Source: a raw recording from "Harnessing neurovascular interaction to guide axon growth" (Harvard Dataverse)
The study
The authors grow microvessels from human brain endothelial cells (hCMEC/D3, unlabelled) and GFP-labelled human brain pericytes in a collagen/hyaluronan hydrogel inside a microfluidic device, for use in spinal cord repair research. No neurons or axons are described in this assay.

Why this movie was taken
It is one of many fields from a barrier assay. Live gels, day 5 per the paper, are perfused through the bulk of the gel with 4-kDa FITC-dextran, with or without thrombin, a barrier-disrupting control. Here the file name indicates static culture (read as grown without flow), device 3, perfusion at 1 µL/min (the paper says 2), and names no thrombin. Grey is 488 nm fluorescence: GFP and dextran share one channel. Single confocal plane, 61 frames, 60.0 s apart, 0 to 60.0 min, 0.82 µm/pixel (field about 630 µm). Time 0 is frame 1; perfusion onset is unrecorded. Smoothed, shrunk, fixed contrast, gamma 0.7; not registered, so drift can move cells or take them out of the plane. An abrupt view change at frame 57 is an imaging artefact (inferred sample or focus shift). The field need not contain a lumen.

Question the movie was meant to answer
How is the perfused dextran distributed in the gel over time, and does it enter any microvessel lumens?

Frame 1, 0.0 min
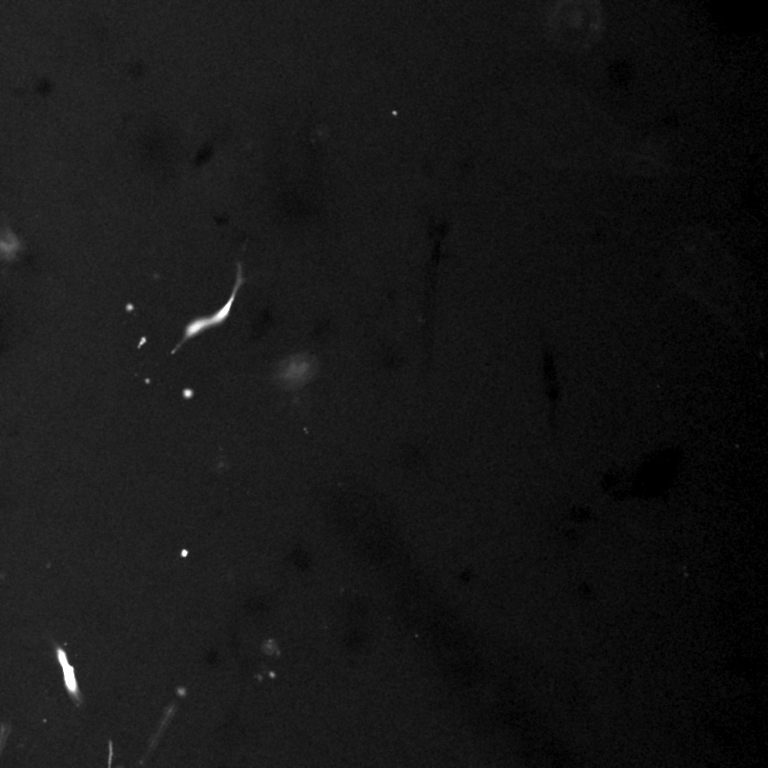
The gel is a small model of the brain's capillary wall. Unlabelled hCMEC/D3 endothelial cells can line up into tubes and seal their contacts with tight and adherens junctions, while pericytes lie along the outer surface and support that seal. Dextran at 4 kDa is small enough to spread quickly through the collagen/hyaluronan mesh, by diffusion and by flow through its pores, but it should cross an intact endothelium more slowly, mostly between cells. How slowly is uncertain: hCMEC/D3 monolayers are only moderately restrictive because they make little claudin-5 (PMC7449095). Because tracer arrives from the gel side, the test runs from outside to inside: a sealed lumen should stay dark within a brightening gel, and a leaky one should fill.

Tracer has probably already begun to arrive. The matrix glows weakly, more on the left than the right, and several spindle-shaped and oval bodies stand out darker than it, as expected of unlabelled cells excluding dextran. Uneven illumination or gel autofluorescence could contribute. A pericyte about 100 µm long, with a thick body and tapering processes, lies left of centre, and another bright spindle, probably a pericyte, lies at lower left; small bright dots may be cell fragments. A broad, faint dark band toward lower right could be an out-of-focus vessel, but no walled lumen is identifiable.

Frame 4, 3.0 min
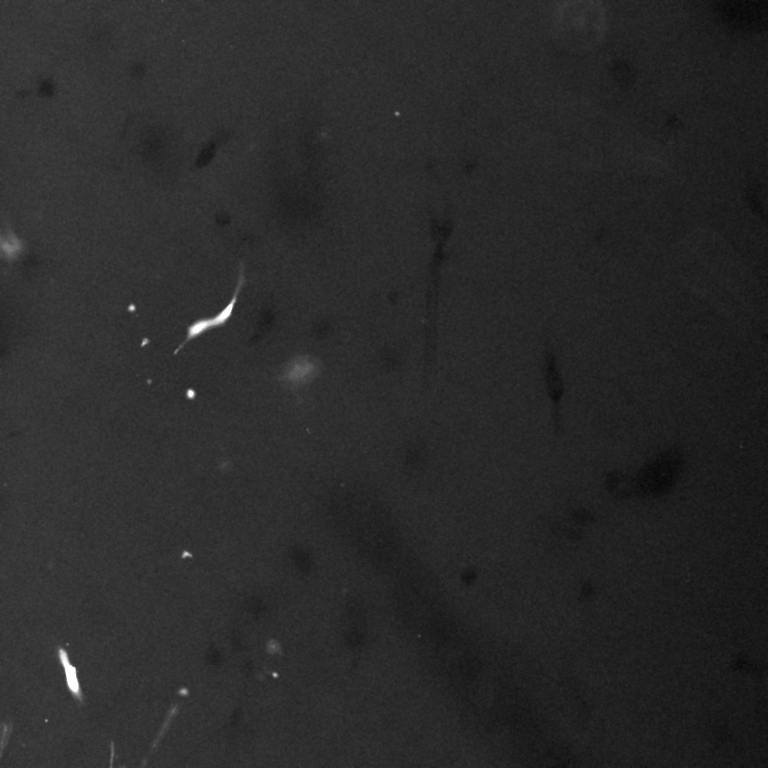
Dextran is now accumulating throughout the gel. The matrix brightens minute by minute, including the initially almost dark right side, while the left stays ahead. This steady rise supports the earlier suspicion that tracer was arriving; autofluorescence or uneven illumination alone would not produce it, though illumination may still exaggerate the left-right slope. A 4-kDa dextran would typically diffuse only 100–200 µm through such a gel in three minutes, so the field-wide rise without a sharp front suggests a broad, shallow gradient being fed, probably with help from pore flow.

The unlabelled cells and their thin processes stand out more clearly because they exclude the tracer as their surroundings fill. The broad band toward lower right brightens too but stays darker than the gel beside it. A sealed vessel or an out-of-focus solid cord would both look like this, and no wall or lumen is resolved. The pericytes keep their overall form; one small bright body changes from round to lobed, perhaps a fragment rotating or shifting through the plane.

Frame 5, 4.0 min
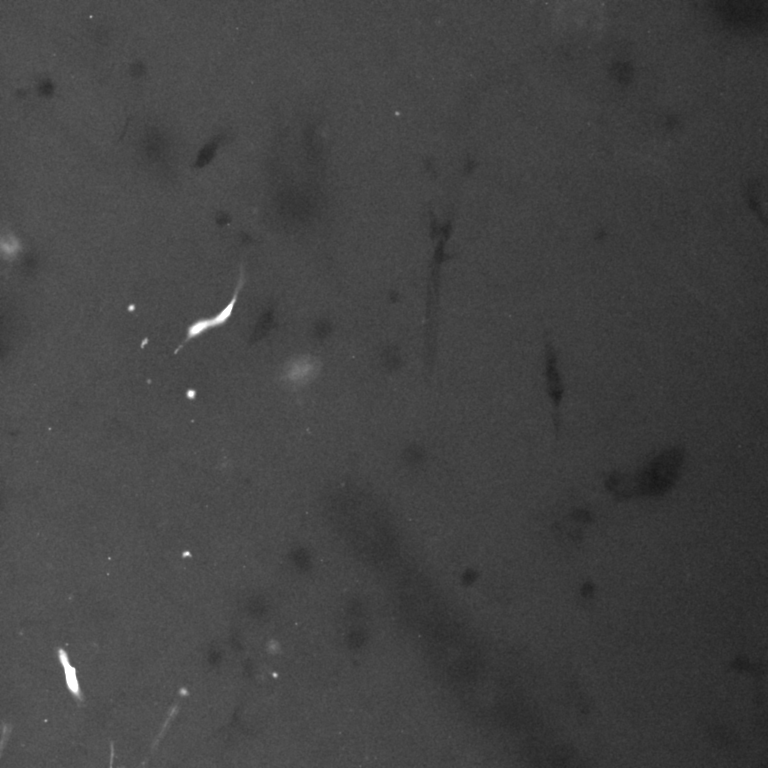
Dextran delivery has sped up: the gel brightens more in this one minute than in the preceding ones, and the initially dim right side rises almost in step with the left. With no sharp front crossing the field, this fits a rising supply helped by pore flow; diffusion alone should smooth such a gradient more gradually. Fine bright specks now dot the matrix, possibly dextran aggregates or particles carried in with the perfusate, though a slight focal shift could also reveal them.

The unlabelled cells still exclude tracer, so their slender bodies and processes now stand out as gaps in the filled gel. The broad band brightens too but stays darker than its surroundings. Tracer in gel above and below it could supply that light, so this is not evidence of leakage, and still no wall or lumen is resolved. The pericytes keep their shape, while fainter GFP-like bodies begin to merge into the dextran signal.

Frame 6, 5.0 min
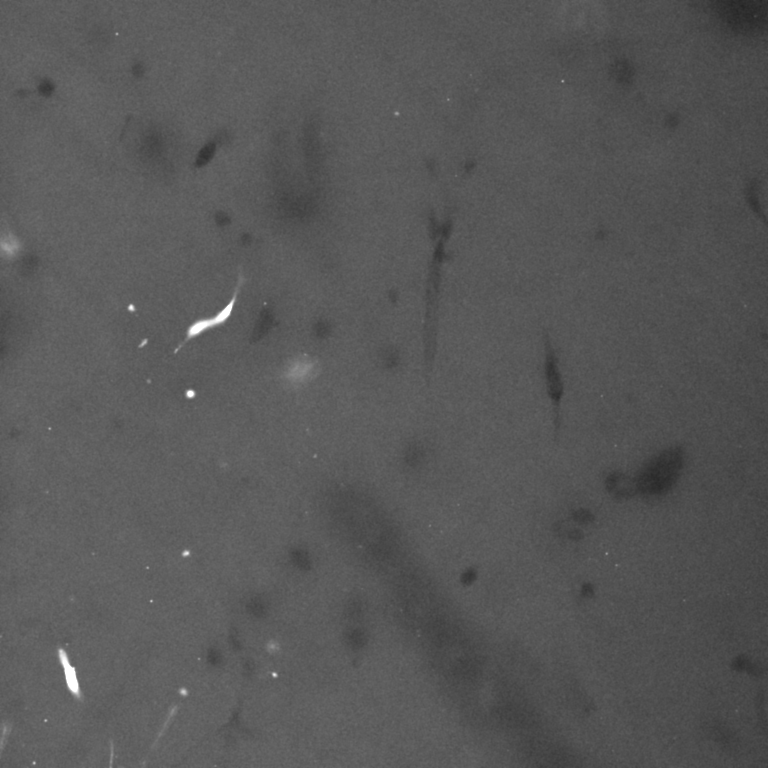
Dextran is still arriving quickly and across the whole field: the gel gains about as much signal on the right as on the left, so the relative left-right difference shrinks. The right edge now holds about what the left held one minute ago, more than 500 µm away. Diffusion would need many minutes to carry tracer that far, so the gel is probably being fed along a broad face or from above or below, with pore flow helping. More fine specks have appeared, and several are in new positions while neighbouring cells and larger bright bodies stay put and equally sharp. That favours particles moving through the pores, by flow or Brownian motion, over the focal shift suggested earlier; in this one minute too few can be linked to give a direction.

The unlabelled cells continue to keep tracer out, and their contrast grows as the gel fills. Beside the large dark body on the right, a small ring about 25 µm across now shows a paler centre. Cells curled around gel, or a small tube already holding tracer, could both look like this, and a single plane cannot decide. The broad band, roughly 50 µm wide, brightens but holds only about 80% of the neighbouring gel's signal, without a resolved wall. The pericytes show no clear shape change.

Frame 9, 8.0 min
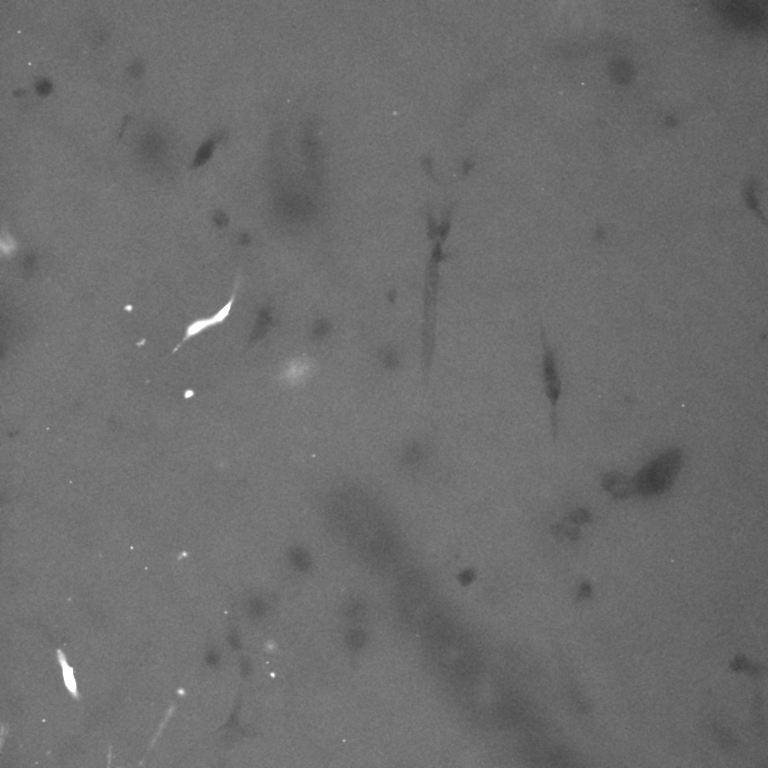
Dextran keeps accumulating in the gel, and the right side is now catching up: it gains at least as much as the left over these three minutes, with the largest step in the first. Supply therefore still outpaces loss, while diffusion and probably pore flow even out the gradient, although some left-right difference remains.

The unlabelled cells still exclude tracer. Above the centre, a forked cell or multicellular cord trails a process about 100 µm long. Its middle is about 15% darker than the gel and within a percent or two of its edges, so it looks like a thin or flattened cell process rather than a tube holding tracer. The centre of the small ring brightens a little less than the gel around it, which gives no support to a tube filling with dextran.

The broad band brightens but remains darker than its surroundings, at about four fifths of their signal, still without a resolved wall, so lumen entry is undecided. Cells and pericytes shift together by about 1.6 µm, consistent with drift rather than migration, and the pericytes keep their shape.

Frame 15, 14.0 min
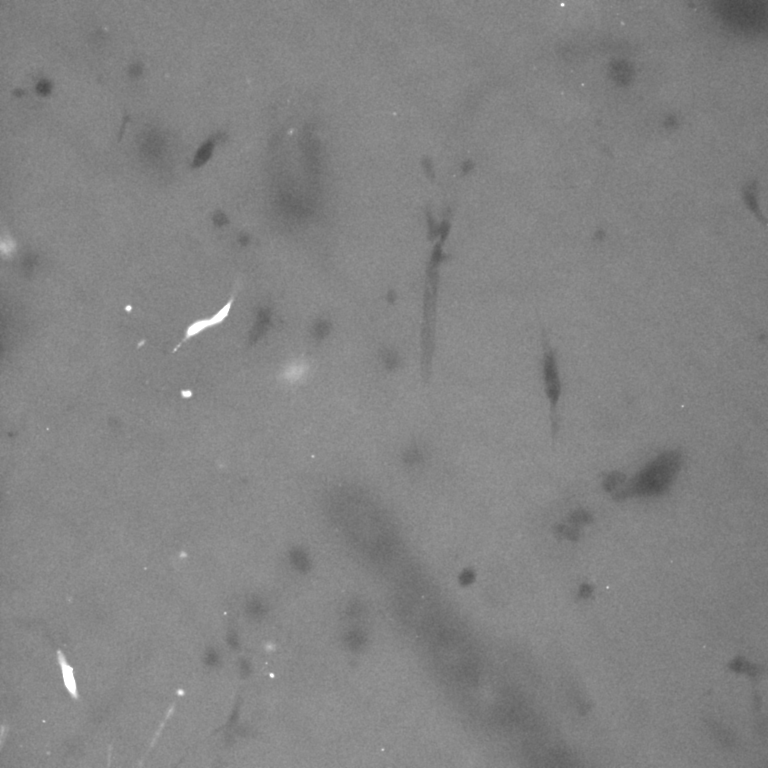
Dextran is still accumulating, but the gel is filling more gradually and evenly. The matrix brightens across all six minutes in modest steps, and the right side nearly matches the left, with only a slight difference remaining. Supply still exceeds loss, while diffusion and probably pore flow erase the gradient.

The broad band brightens strictly in proportion to the gel, holding the same 80% or so of its signal as at 8 min. A 4-kDa tracer should diffuse across 50 µm of open gel or fluid within tens of seconds, so this fixed deficit argues against a freely accessible space and shows no sign of slow filling either. It fits a sealed vessel, a solid cell cord or a body partly out of the plane, and without a resolved wall these cannot be separated. The forked cell's process is evenly dark across its width, and the small ring's centre falls further behind the gel, so neither looks like a tube taking up tracer.

Cells show no obvious migration or swelling. The pericyte keeps its body shape. Its thin upper process fades, and the signal it adds above the gel itself falls, which dextran masking would not cause; the process is probably slipping out of the plane, though retraction is not excluded.

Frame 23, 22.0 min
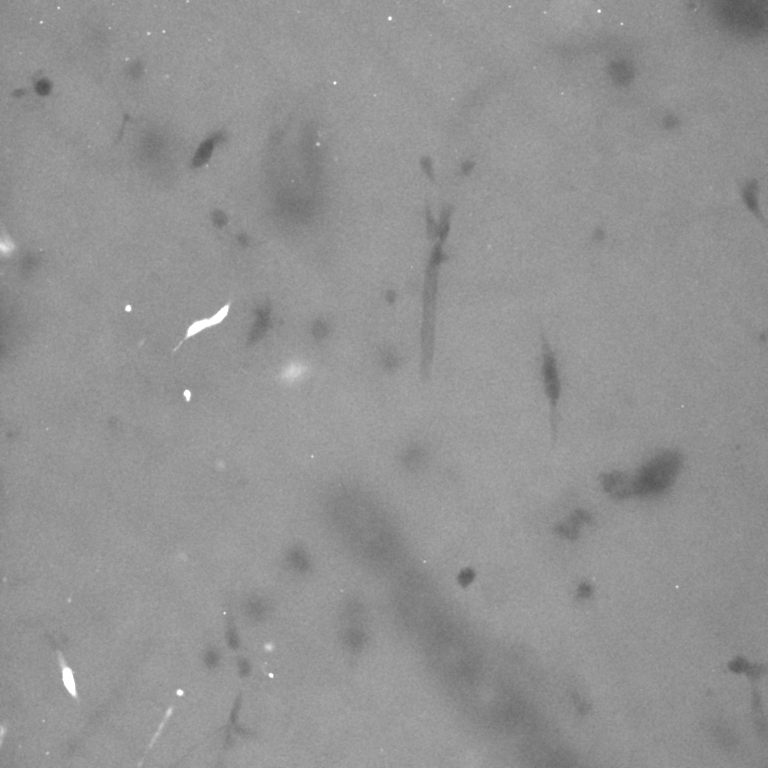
Dextran is still building up in the gel, more slowly than before but steadily and almost evenly: the matrix gains close to a fifth over these eight minutes and little left-right difference remains. Supply still exceeds loss, so the gel has not yet come to a steady level. Most of the sharper specks hold their places for minutes at a time while others come and go, as if the mesh holds some particles and lets others through.

The broad band again brightens in proportion to the gel and stays darker, with no resolved wall. The fixed deficit continues to argue against free exchange, but does not distinguish a sealed vessel from a solid cord. The forked cell's process is almost evenly dark and its middle is nearly a fifth below the gel, so a tracer-filled lumen is not shown. The small ring on the right has closed into a solid dark mass: as the plane drifts, its paler centre turns into cell body, so it was more likely a gap between cells than a tube holding tracer.

Several unlabelled processes sharpen while the lower-left pericyte's upper taper and some small bright bodies dim, suggesting slight axial drift rather than outgrowth or retraction. One small bright body again becomes lobed, possibly a fragment turning.

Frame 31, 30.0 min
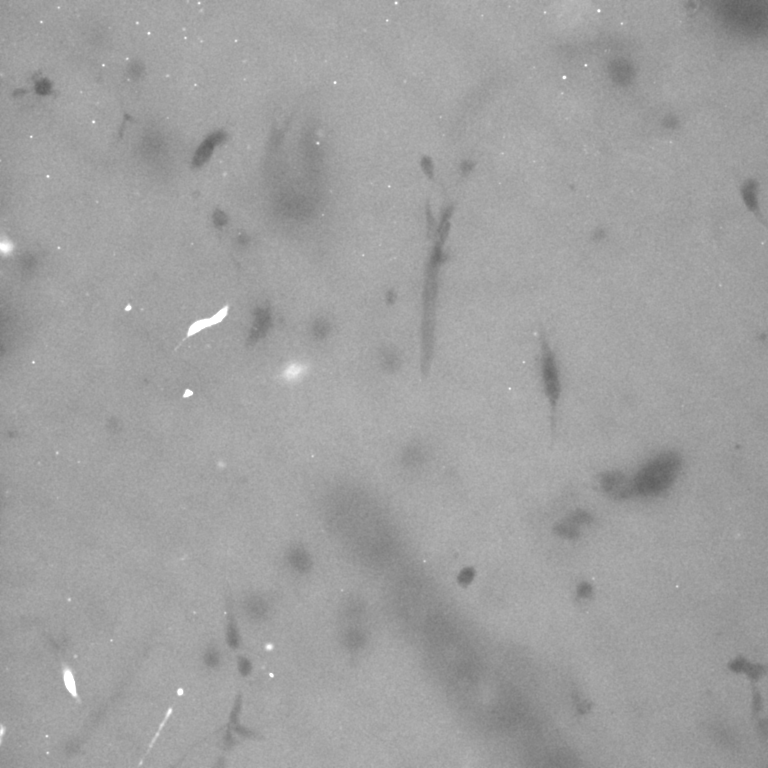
Fluid is now visibly moving through the gel. Fine specks have roughly doubled in number, and the moving ones travel together, away from the side that filled first, at about 30–45 µm per minute, while neighbouring cells stay put. Brownian motion would scatter them in all directions, so this shared heading shows pore flow carrying particles along the original dextran gradient. Dextran itself keeps accumulating almost evenly across the field, about 13% in eight minutes and only a little slower than before, so the gel is still being supplied rather than settling at a steady level.

The broad band keeps the same fraction of the gel's signal. Half an hour without equalizing strengthens the case against free exchange, but with no resolved wall it remains either a sealed vessel or a solid cord. The forked cell's arms now separate around a paler slit, while its long process narrows toward its tip and is darkest in its middle; this looks like cell processes rather than a tracer-filled tube, though one plane cannot settle it.

Several unlabelled cells sharpen while the central pericyte's thin lower process fades, so continued slight axial drift is likelier than remodelling. The small bright body goes from lobed to wedge-shaped, again probably a turning fragment.

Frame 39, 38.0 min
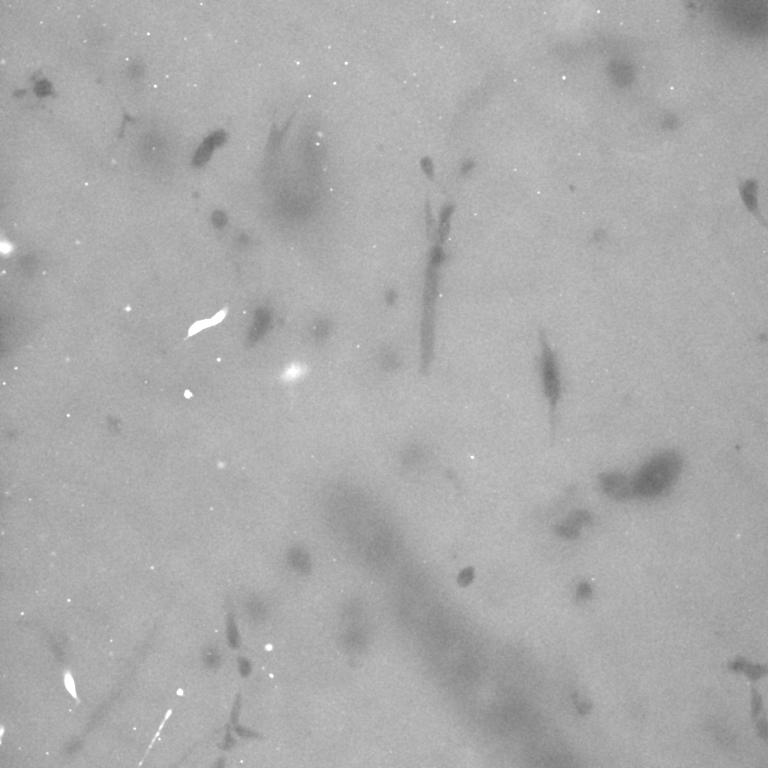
Dextran is still climbing steadily in the gel: the matrix gains about another tenth over these eight minutes, nearly as fast as in the previous eight, and is now almost uniform. Supply is therefore still running ahead of loss. Pore flow goes on carrying fine specks in the same direction, away from the side that filled first, at about 35–45 µm per minute among stationary cells, and their number keeps growing. At that pace a particle would cross the field in about a quarter of an hour, so particles are still being delivered from outside it.

The broad band brightens slightly but stays darker than the gel along its whole length, and no filled core or wall appears. Continued exclusion weakens the case for a leaky vessel without showing that it is a vessel at all. The forked cell's long process now looks more evenly dark, which gives no support to a tracer-filled tube.

At upper left, the horseshoe-shaped unlabelled cell or cell group shows sharper prongs around a paler gap, probably gel between its arms. Other faint processes also sharpen as the central pericyte's lower tip fades further, again favouring slow axial drift over outgrowth or retraction.

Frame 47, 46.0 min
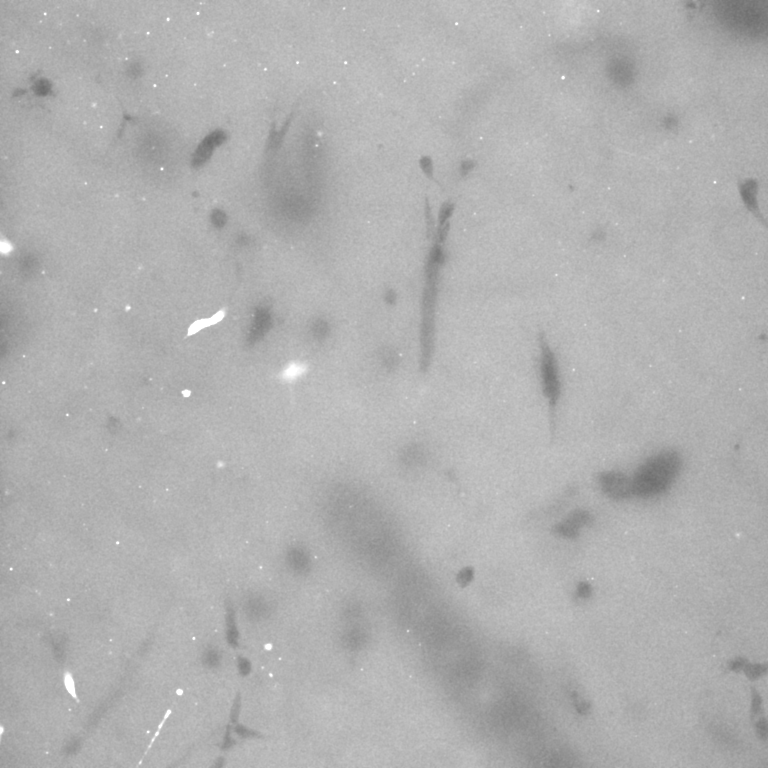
Supply to the gel falls away in this interval. Dextran keeps rising at its earlier pace until about 43 min, then nearly stops gaining within a minute or two, a sharper break than a gel simply nearing equilibrium should show. Pore flow weakens at the same time: specks heading away from the first-filled side slow from roughly 40–50 to about 20–25 µm per minute, and their number stops growing. A drop in the driving pressure or inflow would explain all three; the movie does not show its cause. Almost uniform dextran can then persist simply because little enters or leaves.

The broad band keeps its deficit along its length, with no wall or filled core. Far fewer specks lie along its middle than in the gel on either side, so it probably keeps out particles as well as dextran and reaches close to the focal plane. One sharp speck lies within its blurred outline, near an edge, where gel may still be present. Sealed vessel and solid cord both remain possible.

Near the forked cell, a small unlabelled body now shows a fine tail, and the horseshoe's prongs sharpen, while the central pericyte's lower tip has almost vanished. These opposite changes again fit slow axial drift better than remodelling.

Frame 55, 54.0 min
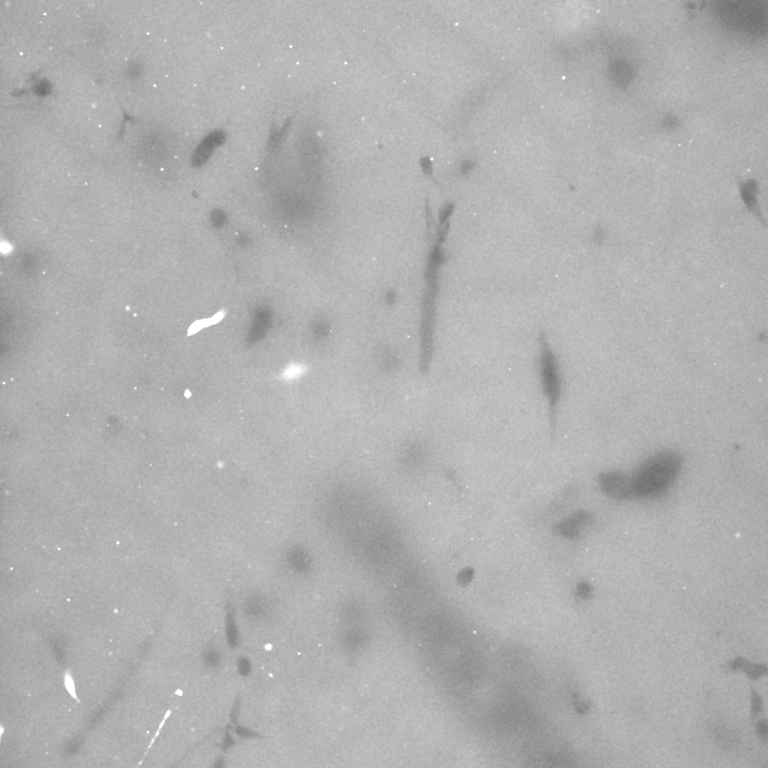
Dextran in the gel holds a level: over these eight minutes the matrix shows no clear gain or loss and stays almost uniform. Transport has weakened rather than stopped. Specks still move together away from the first-filled side, but slow further, from about 15–20 to about 10 µm per minute, so the steady level probably reflects a gel that is already even and poorly fed rather than fast supply matched by fast loss. Other specks hold the same place throughout, suggesting that the mesh traps some particles and lets others pass. One small bright body beside the central pericyte keeps changing outline without travelling far, as a fragment turning in a loose pocket might.

The broad band remains darker than the gel, at the same fraction as before, without a wall or filled core, and specks remain several times rarer along its middle than beside it. The speck noted inside its outline is gone from that spot, another now sits fixed elsewhere within it, and one moves in with the flow near its upper end. Some gel therefore probably lies at the focal plane inside the blurred outline, with the particle-excluding body at or just off the plane; a particle inside a lumen cannot be excluded. Cells and pericytes show no clear remodelling.

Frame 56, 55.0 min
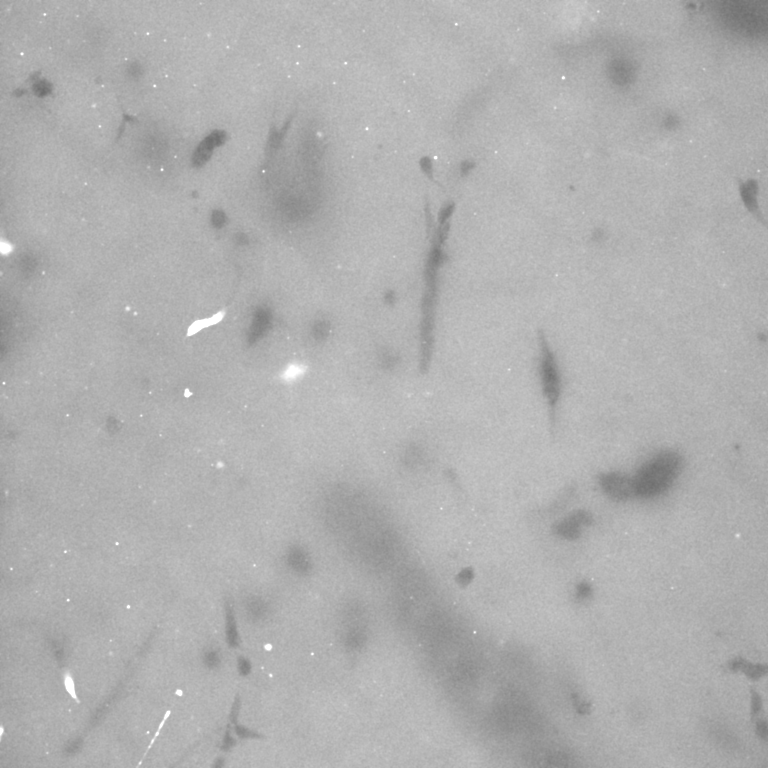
The system is essentially unchanged in this minute. Dextran in the gel stays level and almost uniform, and pore flow continues weakly: moving specks advance about 10 µm in the direction they have followed all along, while trapped ones stay in place, again fitting a mesh that holds some particles and passes others.

The unlabelled cells keep both their positions and their sharpness, including the horseshoe's prongs, the small cell above the forked one and the long thin process at lower left, and the central pericyte's body is the same size and brightness. There is thus no sign of remodelling, pericyte activation or a focal shift yet. The small bright body beside that pericyte turns from oval to lobed in place, probably still a rotating fragment.

The broad band stays darker than the gel, without a wall or filled core. The sharp speck held within its outline has not moved, so it may be caught in gel at this plane, but that does not distinguish vessel from cord.

